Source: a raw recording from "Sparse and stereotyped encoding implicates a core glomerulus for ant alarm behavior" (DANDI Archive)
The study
The authors image odour-evoked calcium signals in living clonal raider ants (Ooceraea biroi) to ask how alarm pheromones are represented across the glomeruli of the antennal lobe, the brain's first smell centre, and how alike this is between individuals. Ants receive alarm pheromones, general odorants or paraffin oil (negative control).

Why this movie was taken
It is one of many recordings, from the general odorant set: 48% 3-hexanone, given from 2.3 to 7.3 s to a 60-day-old worker. GCaMP6s is in olfactory sensory neurons (ObirOrco-QF2, 15xQUAS-GCaMP6s; the line also carries ie1-DsRed); their axons end in glomeruli, which brighten as calcium rises. Right antennal lobe; up lateral, right anterior, though the picture may be rotated or mirrored. Left: fluorescence, dim planes brightened. Right: rise over the first two volumes, black 0% or less, white +259%; falls are not shown, and movement or depth drift can cause speckle, patches or bright edges. Maximum projection of 8 planes, 35-140 µm deep, so depths overlap; sideways movement corrected. 40 volumes, about 1.2 s apart, 0 to 47.18 s; 0.385 µm per pixel.

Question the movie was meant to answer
Does fluorescence in the antennal lobe change around the odour, and if so where, when and for how long?

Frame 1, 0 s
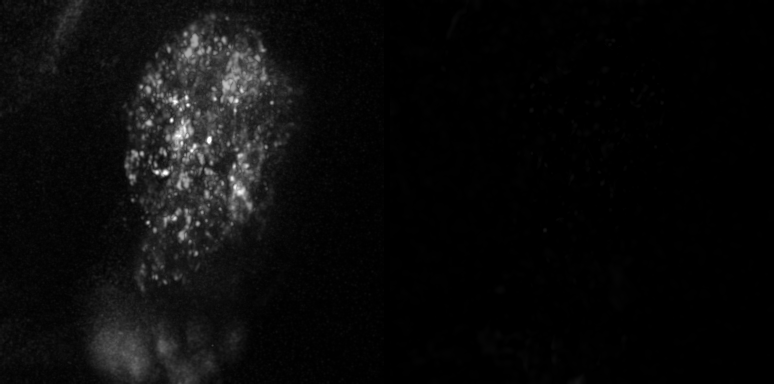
The antennal lobe is at rest here, about two seconds before odour, with its sensory axons holding baseline calcium. Olfactory sensory neurons in the antenna send these axons into the lobe. From work in other insects and this ant, neurons sharing an odorant receptor are thought to converge on the same glomerulus, and the clonal raider ant has roughly 500 glomeruli. Odorant opens receptor-Orco channels, spikes travel down the axon, and calcium enters the terminals, driving transmitter release onto projection neurons and local interneurons. GCaMP6s sits in the sensory neurons, so the signal reports this input rather than the lobe's output.

The experiment asks which glomeruli 3-hexanone, a ketone given at a high concentration, will recruit, and how long their calcium stays up.

The resting reporter outlines an elongated lobe packed with bright grains and small clumps, probably terminals and varicosities, with some possibly autofluorescent. Single glomeruli are hard to separate because depths overlap. Uneven brightness may reflect axon density or GCaMP level as much as activity. The blurred tissue beyond one end cannot be identified from this frame. The rise map is almost empty, with only faint specks, as expected because this volume helps define the baseline.

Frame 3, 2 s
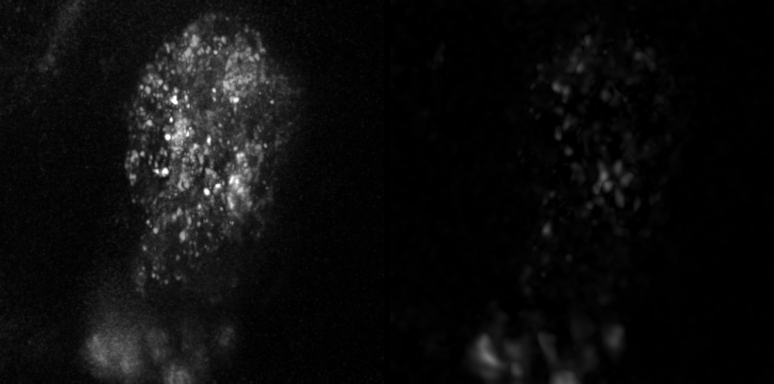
The brain has probably shifted in depth at about the moment the odour valve opens, before sensory input can be recognised. The lobe is unchanged through the volume at 1 s. In the volume at 2 s, which starts at about nominal odour onset, small rises appear across it, strongest in a cluster of patches along one side of its middle.

Early calcium entry into sensory terminals could produce such patches. However, individual grains vanish while others appear, and the blurred tissue outside the lobe changes shape and shows rises at least as strong. Different tissue entering the imaged planes explains that better than axon firing. The same ant's ethanol trial shows a similar scatter of rises at this same moment, so the scatter is not particular to 3-hexanone. A muscle or body movement, perhaps triggered by a change in airflow, could push the brain this way, but the frames do not show its cause.

The lobe as a whole has not brightened. Rises that persist as compact, glomerulus-sized patches while the grain pattern stays steady would point to odour-driven input.

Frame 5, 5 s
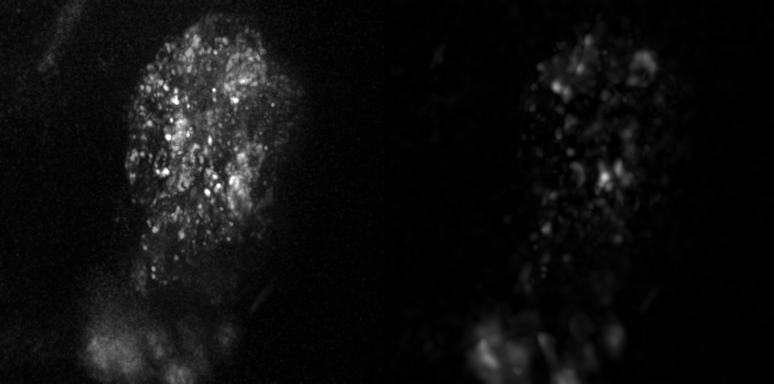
Odour-driven calcium has probably begun to build in a few groups of sensory terminals, with movement still mixed in. At 4 s the blurred tissue outside the lobe falls back much of the way toward baseline, and several neighbours in the mid-lobe cluster fade with it. One patch in that cluster persists, and a pair near the lobe end farthest from that tissue strengthens. The lobe as a whole is still at baseline, so these could be calcium entry or grains left displaced by the earlier shift.

By 5 s, still during odour, the mid-lobe patch is stronger and a rounded patch roughly 13 µm across, plausibly one glomerulus, has risen near the far end. The lobe's mean reporter signal also climbs for the first time, by about 5%. In another 3-hexanone trial from the same ant, calcium rises across the lobe in this same volume, which favours real input arriving now. The outside tissue rises again too, so the brain has probably shifted once more and any single patch is less certain.

Most of the lobe still rises little, but input is only starting, so this does not yet show how many receptor types 3-hexanone recruits. Different rise times could reflect different receptor sensitivities, but movement prevents a firm ordering.

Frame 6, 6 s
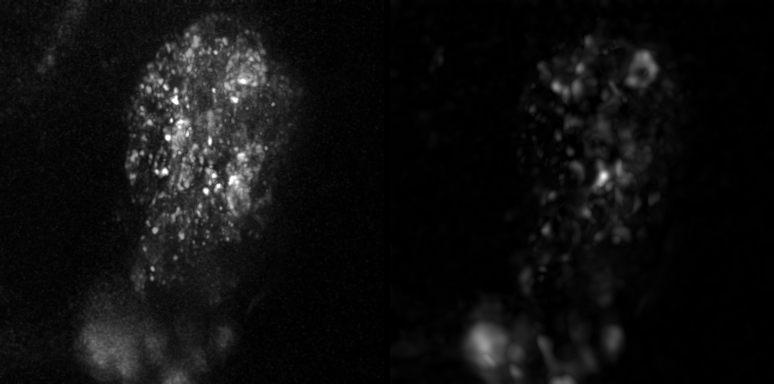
Sensory terminals in the two main candidate sites keep accumulating calcium while 3-hexanone is still on, but the brain is also still moving. The mid-lobe patch holds its place and strengthens by about a third. The rounded patch near the far end strengthens more, and now shows a bright rim around a dimmer centre, which makes a single glomerulus more plausible. In honeybees, axons from one class of antennal sensilla branch mainly in the outer regions of each glomerulus (PMC4148592), so a rim of presynaptic calcium would fit. A small depth shift could draw a similar ring.

Weaker spots and arcs also spread through the mid-lobe and toward the outside tissue. These could be less sensitive inputs joining in, but the blurred tissue outside the lobe gains at least as much and some grains change shape, so I would attribute many of them to movement. Most of the lobe still rises little. Whether the two main patches fall after odour ends at 7.3 s will be a useful test.

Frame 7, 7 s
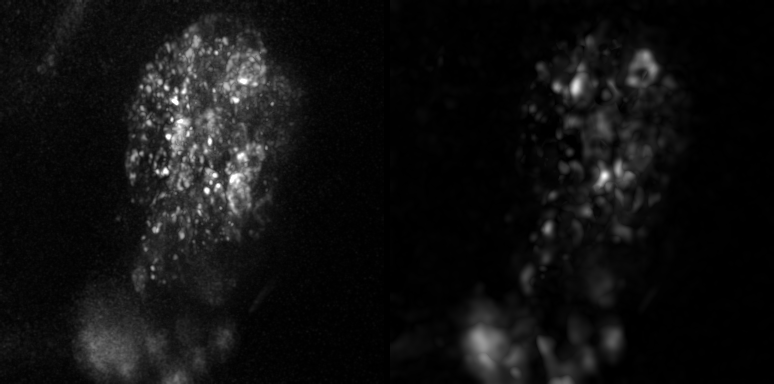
Calcium is now rising in sensory terminals across much of the lobe as this volume begins, at about the moment 3-hexanone is switched off. The lobe's mean reporter signal climbs to about 15% above baseline, from 8% one volume earlier, while the pattern of grains changes little. Terminals brightening in place explain that better than new tissue entering the planes.

The elongated member of the pair near the far end roughly doubles its rise to rival the mid-lobe patch, while its smaller partner barely changes. The ring-shaped candidate glomerulus and the mid-lobe patch gain moderately, a neighbour beside the mid-lobe patch gains too, and a smooth central rise strengthens, perhaps from weaker or deeper terminals.

The blurred outside tissue changes shape but gains little overall, so a shared brain shift explains this jump less well, though a bright grain moving into the imaged planes could still mimic the single elongated site. Gains of different size and timing could reflect receptors differing in affinity or adaptation. The lack of decay is not yet evidence of a lasting response: odour has only just ended, and GCaMP6s itself decays slowly.

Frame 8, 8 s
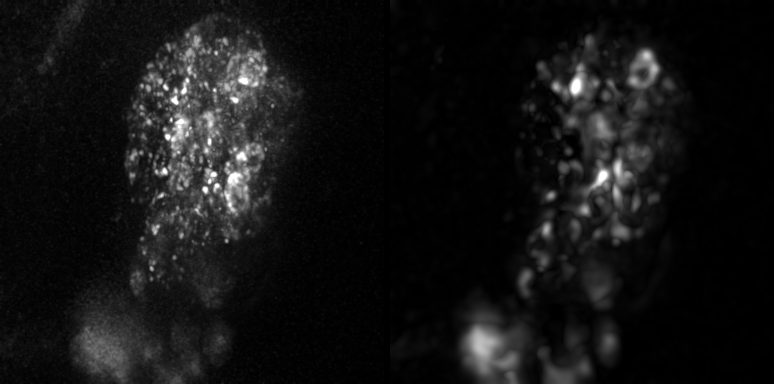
Sensory calcium reaches its highest level across the lobe about a second after 3-hexanone was switched off, although the brain has probably moved again. The lobe's mean reporter signal stands about 25% above baseline, and over half of its projected area now shows a rise above 30%, so the input looks broad rather than confined to a few sites. Odorant lingering around the antenna, continued firing and the slow decay of GCaMP6s could each carry a real response past the nominal offset.

The elongated far-end site and the mid-lobe patch both brighten strongly, the ring-shaped candidate glomerulus gains by over a third while keeping its dim centre, and the smooth central rise strengthens too, perhaps from deeper or weakly driven terminals.

Movement inflates part of this peak. The far-end grains stay largely in place, but toward the outside tissue grains rearrange, slivers and arcs appear beside the mid-lobe patch, and that patch grows a tail. The outside tissue also reshapes and brightens, so I would attribute much of this new fine pattern to displaced bright structures and trust the far-end and central sites more.

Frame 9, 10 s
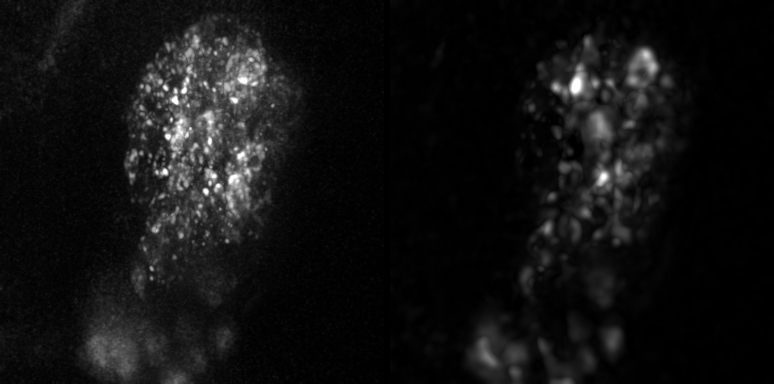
Calcium stays high across the lobe more than two seconds after 3-hexanone ended, while much of the movement-linked signal recedes. The outside tissue loses nearly half of its rise and reshapes, and the slivers and arcs beside the mid-lobe patch dim with it, as expected if the brain has partly shifted back. The lobe's mean reporter signal, by contrast, falls only slightly from its peak, to about 23% above baseline. The elongated far-end site stays bright, and the mid-lobe patch loses its tail but keeps a compact core, so the 8 s note was probably too doubtful about that core.

The smooth central rise also holds or strengthens slightly, which favours real input from deeper or weakly driven terminals over a shared shift. The ring-shaped candidate keeps a bright rim around a centre less than half as strong, so it still looks like one glomerulus with sensory terminals concentrated in its outer part.

Lingering odorant, continued firing and slow GCaMP6s decay remain possible causes of this persistence.

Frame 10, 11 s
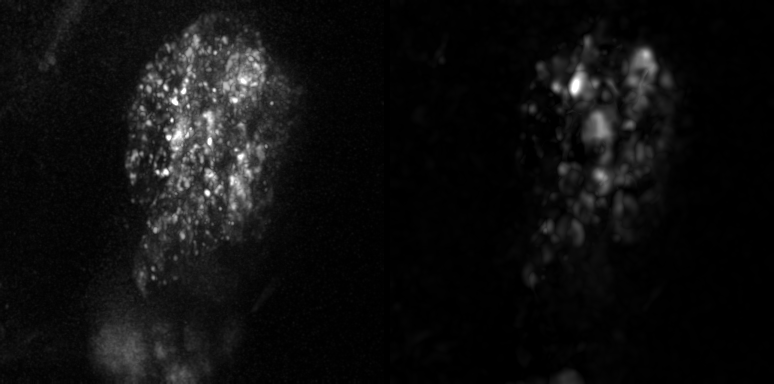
Calcium very probably stays high in the far-end and central sensory terminals almost four seconds after 3-hexanone ended, because their signal outlasts most of the movement-linked one. The blurred outside tissue loses nearly all its rise, keeping only a patch at its far margin, yet the elongated far-end site stays nearly as bright and the smooth central rise holds or strengthens slightly. The lobe as a whole is still about 18% above baseline. A shared brain shift explains that split poorly, so the central site now looks like real input, probably a deeper glomerulus or cluster.

The mid-lobe patch dims and spreads into a softer shape. Its terminals may be starting to clear calcium, but grains around it rearrange, so a depth change could also cause this. The ring-shaped candidate dims a little and gains streaks beside it, but its rim still surrounds a weaker centre. Its ring outlives the shift back of the brain, which makes a glomerular shell more plausible than an outline drawn by movement.

If the mid-lobe decline is real, inputs may be recovering at different speeds, perhaps because their receptors differ in sensitivity to lingering odorant.

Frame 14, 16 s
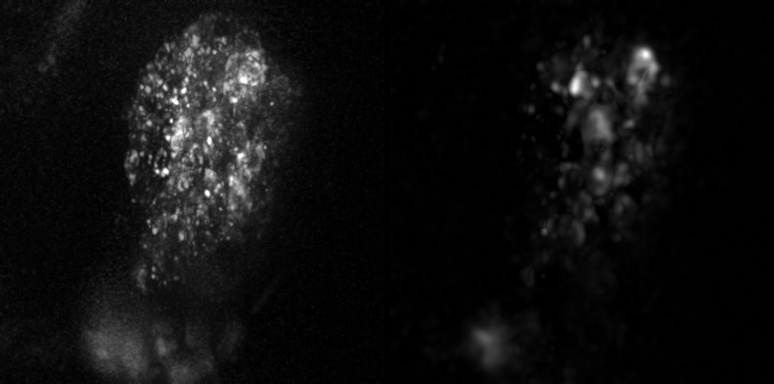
Sensory input to the lobe is probably declining slowly, though calcium still lingers in several terminal groups almost nine seconds after 3-hexanone ended. The lobe's mean reporter signal eases from about 18% above baseline at 11 s to 13% at 16 s. The smooth central rise fades gradually, the mid-lobe patch dims modestly, and the elongated far-end site also falls steadily; its brightest part is clipped in the rise map, which hides some of that early fall. Slow odorant clearance, continued firing and GCaMP6s decay could together produce this gradual decline.

The ring-shaped candidate goes the other way: its outer cap brightens by 13 s and stays bright, while its rim still surrounds a dimmer centre, an outline also visible in the reporter itself. Its late gain could be prolonged input from a receptor slow to recover, but slow depth drift could equally bring brighter terminals into the planes.

The brain probably shifts again at 16 s, when the outside tissue reshapes and rises abruptly, so the somewhat larger step down at the elongated site in that volume is not secure evidence of calcium clearance.

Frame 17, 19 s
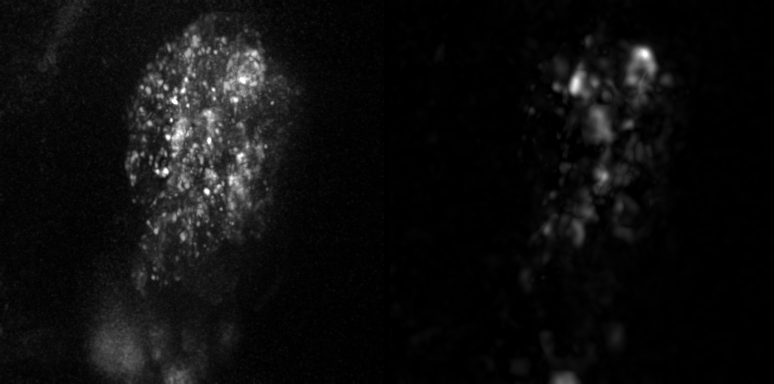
The sensory terminals keep clearing calcium, but slowly, almost 12 s after 3-hexanone ended. Over these three seconds the lobe's mean reporter signal falls from about 13% to 9% above baseline. The central rise loses about an eighth of its strength, most of it by 17 s, and the elongated far-end site weakens only slightly. The ring-shaped candidate keeps its bright cap and rim, and the mid-lobe patch stays compact. The outside tissue's large rise, by contrast, fades from 17 s and is gone by 19 s, leaving a different patch at the edge of the field, so the lobe signals do not simply follow that tissue.

The elongated site does not clearly rebound as that rise fades, which makes its earlier drop slightly more likely to be real clearance, though the brain may not have returned to its old depth.

GCaMP6s decay alone, usually a few seconds, is becoming too short to explain this persistence. Lingering odorant or prolonged firing could sustain input, and fly sensory axons can also respond beyond odour offset (PMC5960692). A lasting depth offset could also hold a steady rise, particularly in the faint arcs and partial rings toward the outside tissue.

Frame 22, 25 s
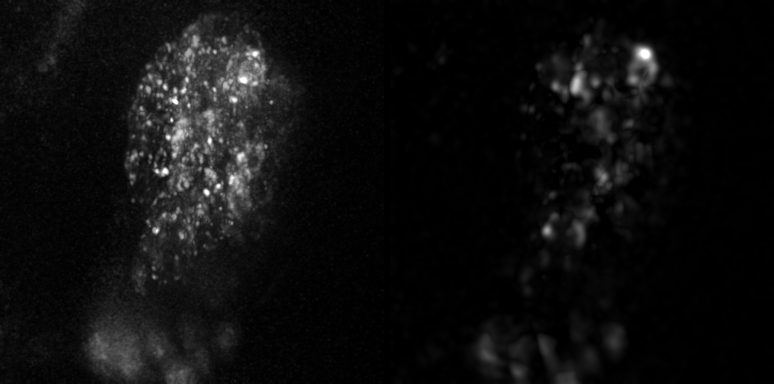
Most responding sensory terminals are probably still clearing calcium slowly, almost 18 s after 3-hexanone ended. The smooth central rise keeps fading, and the elongated far-end site weakens a little without disappearing. At 22 s, when the outside tissue comes almost back to baseline, these sites and the mid-lobe patch all stay up, so their persistence does not depend on that tissue's momentary shifts, though a lasting offset within the lobe remains possible.

The ring-shaped candidate keeps its rim, but its cap becomes a compact bright spot by 24 to 25 s. Grains in the reporter sharpen at the same place, and no odour is being delivered, so slow depth drift now explains this late gain better than the prolonged input suggested at 16 s.

One spot in the lobe's narrow part strengthens at 23 s, dims at 24 s and returns at 25 s, as the outside tissue switches between similar patterns. It is therefore probably moving in and out of the planes rather than firing.

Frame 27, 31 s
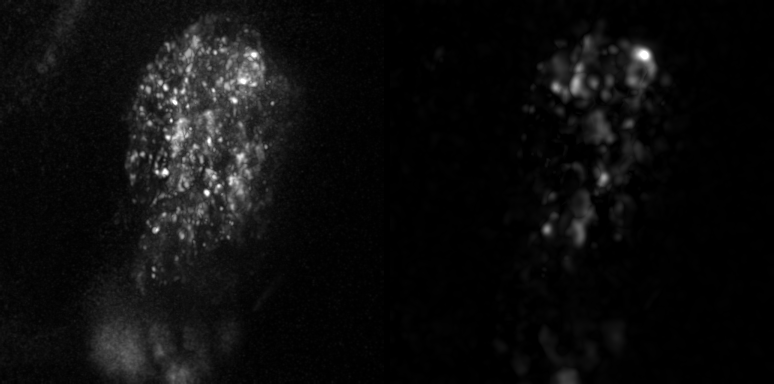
Calcium clearance has become very slow almost 24 s after 3-hexanone ended, and the sites no longer behave alike. The elongated far-end site loses about an eighth of its rise over these six seconds, continuing its steady decline, and the lobe's mean reporter signal eases to about 2% above baseline. The smooth central rise pauses at about half its peak, and the ring-shaped candidate with its bright cap changes little. Sustained sensory firing or lingering odorant could maintain the signals that hold, but a lasting depth offset from the first two volumes explains them at least as well, most of all at the cap.

Superimposed on this, the brain probably keeps shifting back and forth. The outside tissue nearly loses its rise at 27 s, regains it from 28 to 30 s with changing shape, and mostly loses it again by 31 s. The narrow-part spot dips at 27 s and recovers at 28 s, while its curved neighbour stays up throughout. Rhythmic pumping or muscle movement is a possible cause, but sampling every 1.2 s is too slow to tell.

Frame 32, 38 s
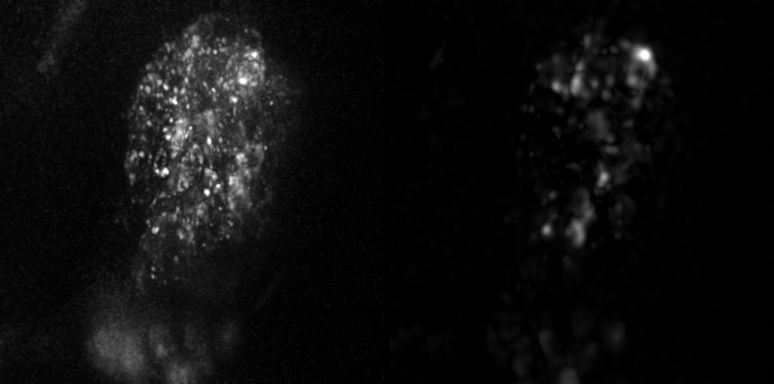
The elongated and central sensory terminals keep losing calcium slowly about 30 s after 3-hexanone ended, while the brain probably keeps shifting back and forth. The elongated far-end site falls by nearly a fifth over these six seconds and the smooth central rise by about a quarter. The lobe's mean reporter signal has come back to about its pre-odour level, so the broad response is essentially over even though separate spots remain raised.

The outside tissue's rise strengthens at 34 s, nearly vanishes at 35 s, surges at 36 s and mostly falls again by 38 s. The narrow-part spot follows it, dimming at 35 s and peaking at 36 s. So does the mid-lobe patch, which briefly extends toward the narrow part at 36 s, so the 25 s claim that its signal did not depend on these shifts was too strong. Terminals moving through the planes explain this faster and more simply than repeated firing without odour.

The bright cap holds and the narrow part's curved neighbour strengthens. GCaMP6s decay cannot explain signals that hold or grow this late without odour, so a lasting or growing depth offset is the likelier cause at those two sites.

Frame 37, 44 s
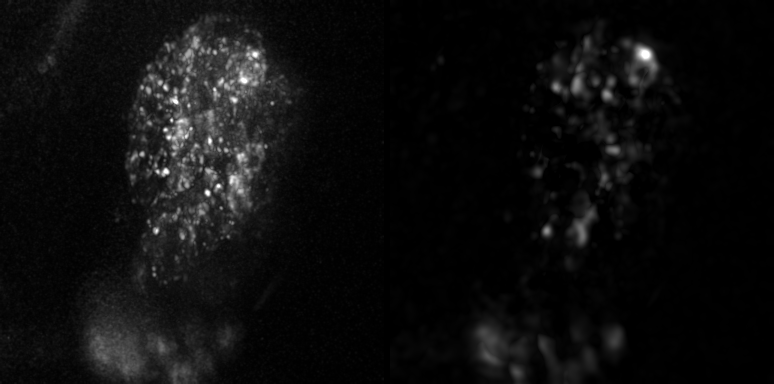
The remaining odour signal keeps fading almost 37 s after 3-hexanone ended, while the brain keeps drifting and shifting. The smooth central rise is down to about a quarter of its peak and breaks into grains, and the elongated far-end site also weakens a little. Their fall continues through volumes in which the outside tissue is nearly at baseline, so slow calcium clearance explains it better than the latest shift.

The most conspicuous newcomer is a short bar beside the central site, faint at 38 s, which strengthens until 41 s and stays. Fresh grains sharpen there in the reporter and no odour is on, so terminals have probably drifted into the planes. The outside tissue nearly loses its rise at 40 s, then surges at 42 s and stays raised but reshaped at 44 s. The narrow-part spot dims and partly recovers, and small new spots appear at the lobe's side and near the far end by 44 s, probably for the same reason.

The mid-lobe patch dims at 39 and 44 s but recovers between, out of step with the outside tissue, so the 38 s claim that it follows that tissue was too simple; different depths may move differently. The narrow part's curved neighbour and the bright cap persist, still best explained by a lasting depth offset.

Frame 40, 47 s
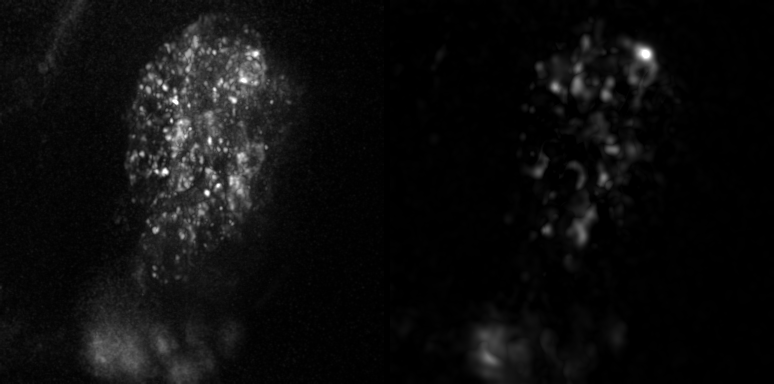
The sensory terminals show no new odour-linked change as the recording ends, almost 40 s after 3-hexanone stopped, while the brain probably keeps moving through the imaged planes. The outside tissue almost loses its rise at 45 s, then regains and reshapes it by 47 s. The narrow-part spot dims, recovers and dims again, while the mid-lobe patch jumps at 45 s, holds at 46 s and then fades, so the two still move out of step. The smooth central rise stays at about a quarter of its peak and the elongated far-end site at somewhat over a third.

The bar beside the central site, the narrow part's curved neighbour and the bright cap persist, and a mid-lobe arc strengthens, probably through depth drift.

Overall, calcium probably rose in terminals across much of the lobe during odour, was highest just after it ended, and then declined over some 20 to 30 s. The lobe's mean reporter signal has returned to its starting level or slightly below. Scattered spots still show as rises because the map hides the places that fell, so they do not by themselves show a response still running. Movement and possible bleaching keep the exact duration uncertain.

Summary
Olfactory sensory neurons carry odour signals from the antenna to glomeruli in the lobe, where spikes admit calcium into their terminals and GCaMP6s reports this input. Before odour (0-1 s) the terminals were at rest. At 2 s, about nominal odour onset, scattered rises appeared, probably from brain movement: tissue outside the lobe changed too, and the same ant's ethanol trial shows a similar scatter at that moment. From 5 s the lobe's mean signal climbed, peaking about 25% above baseline at 8.5 s, when over half of its projected area had risen by more than 30%. Movement inflated that peak, but at 11 s the mean was still about 18% up with the outside tissue nearly back to baseline, the best evidence for real input. The strongest sites were an elongated far-end site, a central site strongest at about 11 s, a mid-lobe patch and a ring-shaped candidate glomerulus. The elongated and central sites then declined slowly, and the lobe mean reached baseline by about 33 s. Late gains at the ring's cap, the narrow part's curved site and a bar beside the central site probably come from depth drift.

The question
Yes, with limits. Fluorescence rises around the odour, probably as sensory calcium input: broadly across the lobe, and most securely at the elongated and central sites. Build-up is visible by 5 s, clear at 7 s, highest at 8.5 s, and outlasts odour offset at 7.3 s. The central rise halves by about 25 s and the elongated site by about 34 s. Slowly declining sites also appear in another 3-hexanone trial from this ant and in a different ant, so depth change alone is an unlikely cause. In old workers one glomerulus is reported to decline more slowly after 3-hexanone than in young ones (PMC11265976). The exact duration stays uncertain, because movement recurs and bleaching may lower the late mean. The same ant's ethanol trial shows no rise in lobe mean through 8.5 s but gains about 9% by 13-16 s. Ethanol is an odorant, not a blank, so without this ant's paraffin oil trial specificity is not established.

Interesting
1. The candidate glomerulus shows a rim around a dimmer centre from 6 s to the end, and a ring lights up in a similar place in this ant's other 3-hexanone trial. Sensory terminals may occupy mainly its outer shell, as reported for some honeybee sensory axons (PMC4148592). Confidence is moderate, because depth shifts alter the ring's cap. Fine depth stacks with synapsin staining and labelled projection neurons would test it.

2. Responses to the same odour and concentration differ greatly within this ant: here the lobe mean rises about 25% and fades, whereas in its other 3-hexanone trial it roughly doubles and stays up for the whole recording. Trial order, adaptation, odour delivery or brain position could each contribute; the movies do not say which. Confidence in the difference is fairly high, though that trial also moved. Repeated trials in known order with measured odour delivery would test it.

3. Tissue outside the lobe shifted near odour onset and repeatedly later, without further odour. Muscle activity or haemolymph pumping could move the brain. I am fairly sure of movement, but not of its cause or any link to odour. Filming the ant's body while imaging a calcium-insensitive marker in the same axons, with odour, oil and no-stimulus trials, would separate these.

